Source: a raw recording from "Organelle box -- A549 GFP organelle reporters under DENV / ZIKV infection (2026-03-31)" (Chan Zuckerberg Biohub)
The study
Live A549 human lung adenocarcinoma cells, each well carrying one GFP-tagged organelle marker, are imaged in 3D every 6 h on a spinning-disk confocal, with Dengue virus, Zika virus or no virus. The collection allows organelles to be compared across these conditions; for this marker it has 9 Dengue, 9 Zika and 17 uninfected fields.

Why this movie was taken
It is one uninfected control field, well A3; no virus was added. Left panel: GFP-tagged EEA1, a marker for early endosomes, as the archive's maximum projection, which may not span the cells' whole depth; gamma 0.7, fixed contrast, brightest parts can saturate. Right panel: label-free phase of the same field, one plane, reconstructed from brightfield. Both are grey. 0.352 µm per pixel. Only 4 frames, at 0, 6, 12 and 18 h after the first frame; filming began a few hours after virus was added to the infected wells. Cells can move, divide or detach unseen between frames. No correction for bleaching, drift or focus was added. Fields of one well may overlap and are not independent replicates. The field was not chosen for what it shows and may be uneventful.

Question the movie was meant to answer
Without virus, what do the EEA1 signal and the cells' number, shape and arrangement look like over 18 h, and does anything change, as a baseline for the infected wells?

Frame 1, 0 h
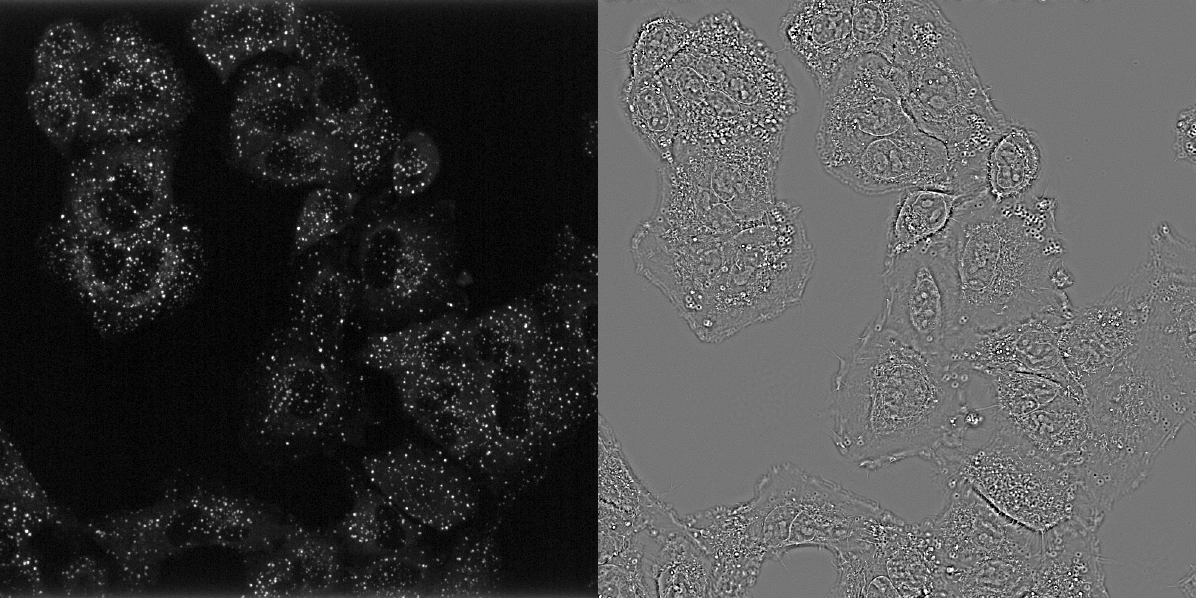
These A549 lung epithelial cells maintain a scattered population of early endosomes, the first sorting stations for material taken in at the plasma membrane. EEA1 is known to bind these membranes through Rab5-GTP and the lipid PI3P, and its long coiled coil tethers incoming vesicles so they can fuse (PMC8491906). Cargo is then recycled to the surface or passed on toward lysosomes. Dengue and Zika viruses enter through endocytosis and later remodel host membranes; in monkey kidney cells dengue particles reach early endosomes within minutes (PMC2592694). Because filming starts hours after inoculation, the infected wells would mostly report on later infection; this virus-free well shows what time in culture does alone.

At 0 h the cells form subconfluent islands covering a little under two thirds of the substrate. Most are flat and spread with thin margins. Two compact, sharply outlined cells near the centre still show nuclei with nucleoli, so they are probably interphase cells not yet spread. A domed, granular cell at lower right, with retraction fibres at its edge and no clear nucleus in either channel, may be entering mitosis. Nearly every cell carries many separate EEA1 puncta, from around the nucleus out to the periphery, and one flat central cell also gathers them into a patch beside its nucleus. A fainter haze that is lower over most nuclei probably includes cytosolic EEA1; puncta over nuclei can be endosomes above or below them, merged by projection. Haze and punctum brightness differ between neighbours, perhaps through tag expression or cell thickness.

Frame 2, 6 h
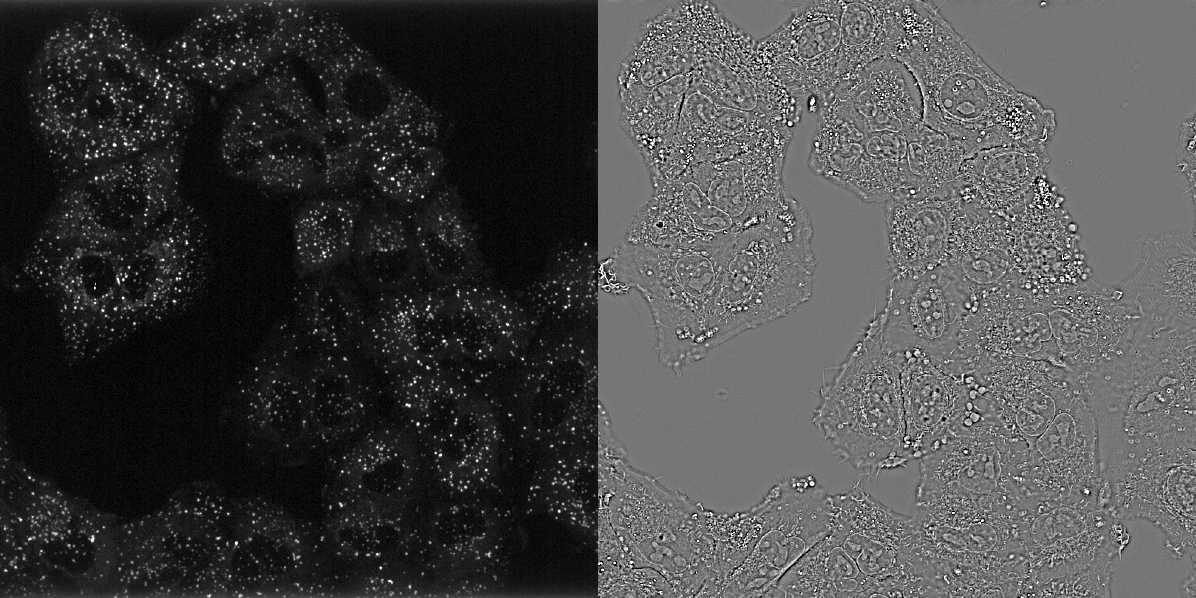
The epithelial cells are knitting into a more continuous sheet while keeping a dispersed early-endosome population. Cells now cover about 72% of the substrate, up from a little under two thirds. The two islands at the top now touch, an opening inside the sheet between the central strip and its right-hand neighbours has closed, and another at the bottom edge has filled. The two compact central cells have flattened, which argues that they were re-spreading, perhaps after division, rather than rounding up to die. The cell at the inner edge of the central strip has been replaced by two nuclei either side of a straight border. Division probably contributed, but migration across the unseen 6 h could do the same. The domed cell at lower right is gone, and flat cells with clear nuclei occupy its place, as expected if it divided and its daughters spread, though it may simply have flattened.

EEA1 puncta remain small, separate and abundant; their density, near 57 per 1000 µm² of occupied area, and their typical brightness match 0 h. Several cells concentrate them beside the nucleus, probably through dynein transport along microtubules; in other human cell lines this position is lost when microtubules are depolymerised (PMC7194439) and dynein drives most long inward runs (PMC3167862). One cell already had such a patch at 0 h, so this is ordinary cell-to-cell variation, not a clear trend.

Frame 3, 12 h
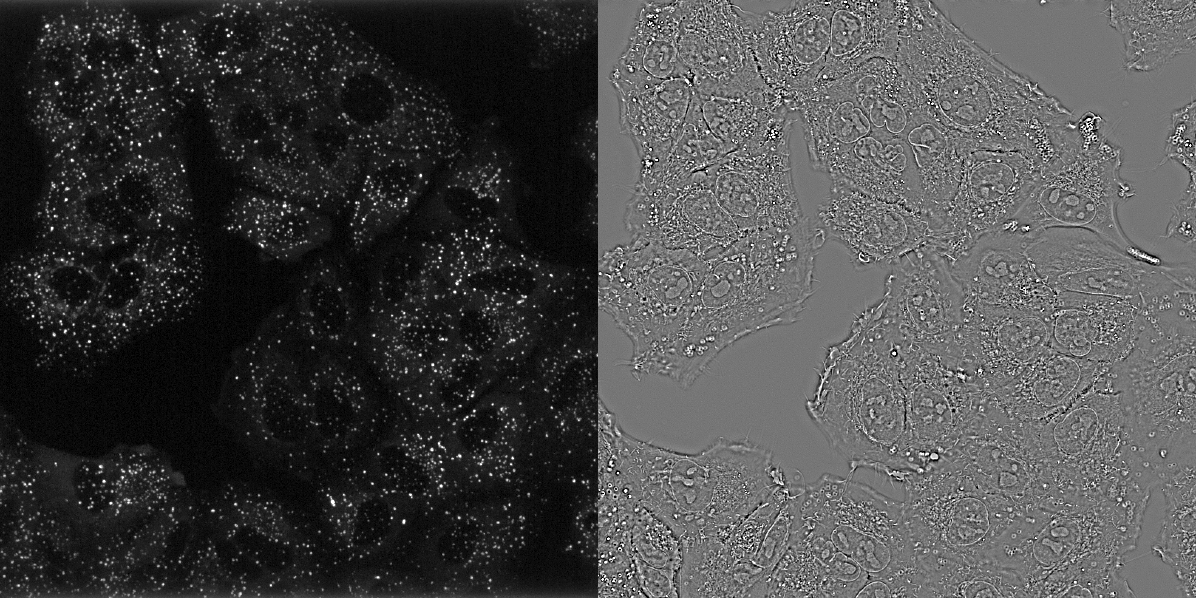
The epithelial cells are spreading fastest in this interval, and the two large areas of open substrate, central and right-hand, have each shrunk by about half as coverage climbs from about 72% to about 85%. At the lower left, a cell now extends a broad, thin lamella into the central gap, its margin lying some 20 to 25 µm beyond the 6 h edge; Rac- and Arp2/3-driven actin assembly probably powers it. On the opposite side, another cell spreads beyond the former island edge, with a concave free margin suggesting tension between its attachments, and a further cell has entered from the upper right, so migration clearly contributes. The small EEA1-rich cell linking the central groups has probably shifted with the upper group, leaving mainly thin cytoplasm across the link: neighbours rearrange while the sheet as a whole closes. Nuclei in the upper left island are easier to count now that its granular cells lie flatter; division may have added some, though none was caught.

EEA1 puncta stay mostly small and separate, at unchanged density, about 59 per 1000 µm² of occupied area. A few EEA1 structures, chiefly in the right half, are unusually bright, elongated or chained, reaching about 3 µm; they could be fused or tubulating endosomes, or neighbours merged by projection. The lower left cell has diffuse EEA1 signal nearly twice the field's typical level and puncta crowded to one side of its nucleus, perhaps reflecting higher cytosolic tag and microtubule-based clustering. Dim and bright neighbours persist elsewhere, so this is a single-cell difference rather than a field-wide endosome response.

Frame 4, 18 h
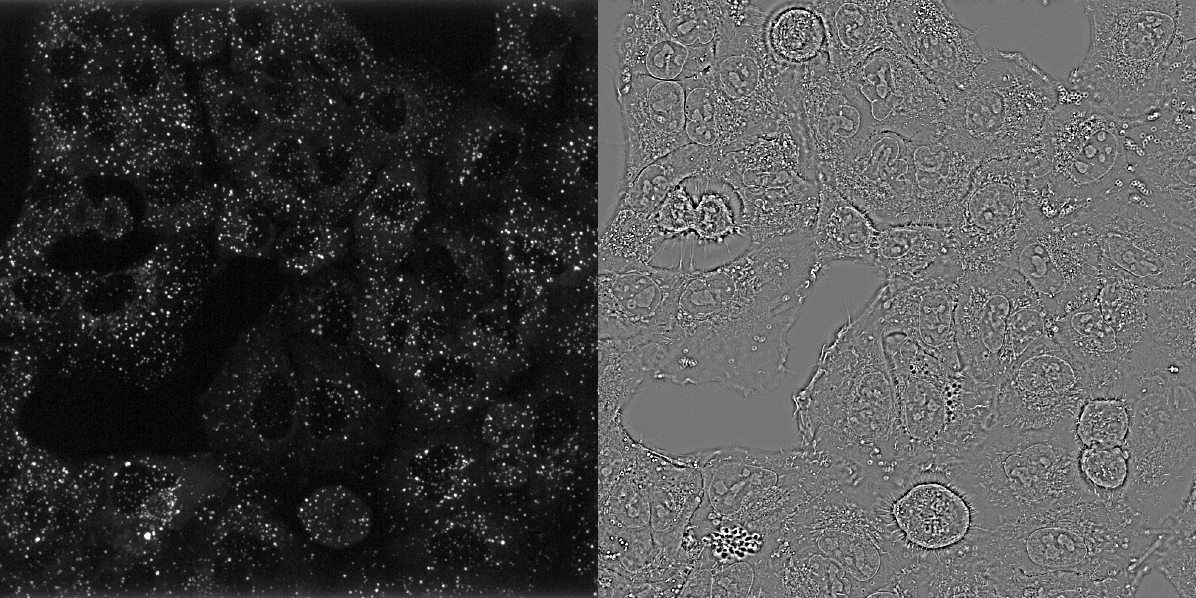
The epithelial cells are now dividing while filling the remaining open substrate, of which they cover about 93%. In the upper left island, a cell has rounded, pulled away from its surroundings on thin retraction fibres and pinched into two lobes, consistent with cytokinesis; each lobe has a central space with less EEA1, probably a re-forming nucleus. A touching pair of compact cells at lower right is probably newly divided daughters. Two other round cells, one at the top and one near the bottom, are probably mitotic. Migration also contributes: the cell at the upper right has moved further in, the gap on the right has largely closed and the central one has narrowed.

Most cells keep small, scattered EEA1 endosomes at the same density as at 12 h, with no loss of typical brightness. In the round cells near the top and bottom, haze and puncta fill the profile without a clear nuclear void, as expected once the nuclear envelope breaks down. In the bottom one the haze dips slightly in a central band with most bright puncta on either side, perhaps where chromosomes and spindle exclude them; in another human line EEA1 overlaps less with Rab5 endosomes on the metaphase spindle than with those elsewhere (PMC6163544). One endosome at the upper right is ring-shaped, about 2 µm across. In the EEA1-rich lower left cell, a saturated spot about 3 µm wide overlies the edge of a new refractile cluster of unknown identity, so it may be an enlarged endosome, a clump of them, or autofluorescent debris. Such isolated large structures occur without added virus.

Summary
A549 cells take in surface material through early endosomes, where EEA1 tethers membranes bearing Rab5-GTP and PI3P before cargo is recycled or sent toward lysosomes. Over 18 h, the uninfected cells kept this compartment mostly as small, separate puncta while the population grew and spread, covering a little under two thirds of the substrate at 0 h, then about 72%, 85% and 93%. At 0 h they formed subconfluent islands. By 6 h the upper islands touched, internal openings had closed, and two compact central cells had probably re-spread. By 12 h both large gaps had roughly halved: cells at lower left and right extended into open substrate, one entered from the upper right, and the central link between groups thinned. By 18 h the right-hand gap had largely closed and only a smaller central gap remained. One cell was pinched into two lobes, a touching pair looked newly divided, and two round cells were probably mitotic. Division and migration therefore both probably contributed to the filling. Some cells gathered endosomes beside the nucleus at every time, and isolated large EEA1 structures occurred at 12 and 18 h, without a field-wide change.

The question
The movie answers partly. EEA1 puncta stayed at about 57 to 59 per 1000 µm² of occupied area in all four frames, with steady typical brightness and haze, so neither bleaching nor a field-wide endosome response is evident; fewer than 0.1% of pixels saturate. Dim or bright and scattered or juxtanuclear cells coexist throughout. Visible nuclei rose from roughly 33 to 48 by eye, in step with coverage, so occupied area per cell barely changed: the sheet filled more than it compressed. Rounded cells are most evident at 18 h. Three other control fields also filled, with puncta density changing by no more than about 15%, so infected wells should be compared at matched time and coverage, with mitotic cells set aside. Isolated large EEA1 structures were also found in the other controls from their first frame, and in one dengue and one Zika field, so they cannot by themselves indicate infection. Endosomes were not counted per cell, and projection and focus limit size readings. Four time points cannot give endosome movement or division rate, and these few fields from two control wells cannot define normal variation.

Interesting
1. The two adjacent cells at the inner edge of the central strip, where one cell lay at 0 h, both have lower EEA1 haze than the field from 6 to 18 h. The 0 h cell was nearer the field's typical level, so they may be sisters that inherited similar content, or cells that spread thinner; by 18 h one has roughly half the puncta density of the other around its nucleus. Confidence is low to moderate; frequent lineage imaging with endogenous EEA1 staining would test it.

2. The EEA1-rich cell at lower left carries an exceptionally bright spot at the edge of a refractile cluster at 18 h. It could have engulfed debris, be forming vacuoles, or merely lie beneath autofluorescent debris. Confidence is low that the two are linked; z-stacks with dextran, LysoTracker, a membrane marker and an empty fluorescence channel would separate these options.

3. The round cells near the top and bottom have puncta about as bright as, or brighter than, those of flat cells, whereas the pinched cell has a similar density of dimmer puncta. EEA1 binding or endosome size may fall as cells exit mitosis, but tall cells may also extend outside the projected depth. Confidence is low; full-depth imaging every few minutes with chromatin and Rab5 or PI3P reporters would test it.

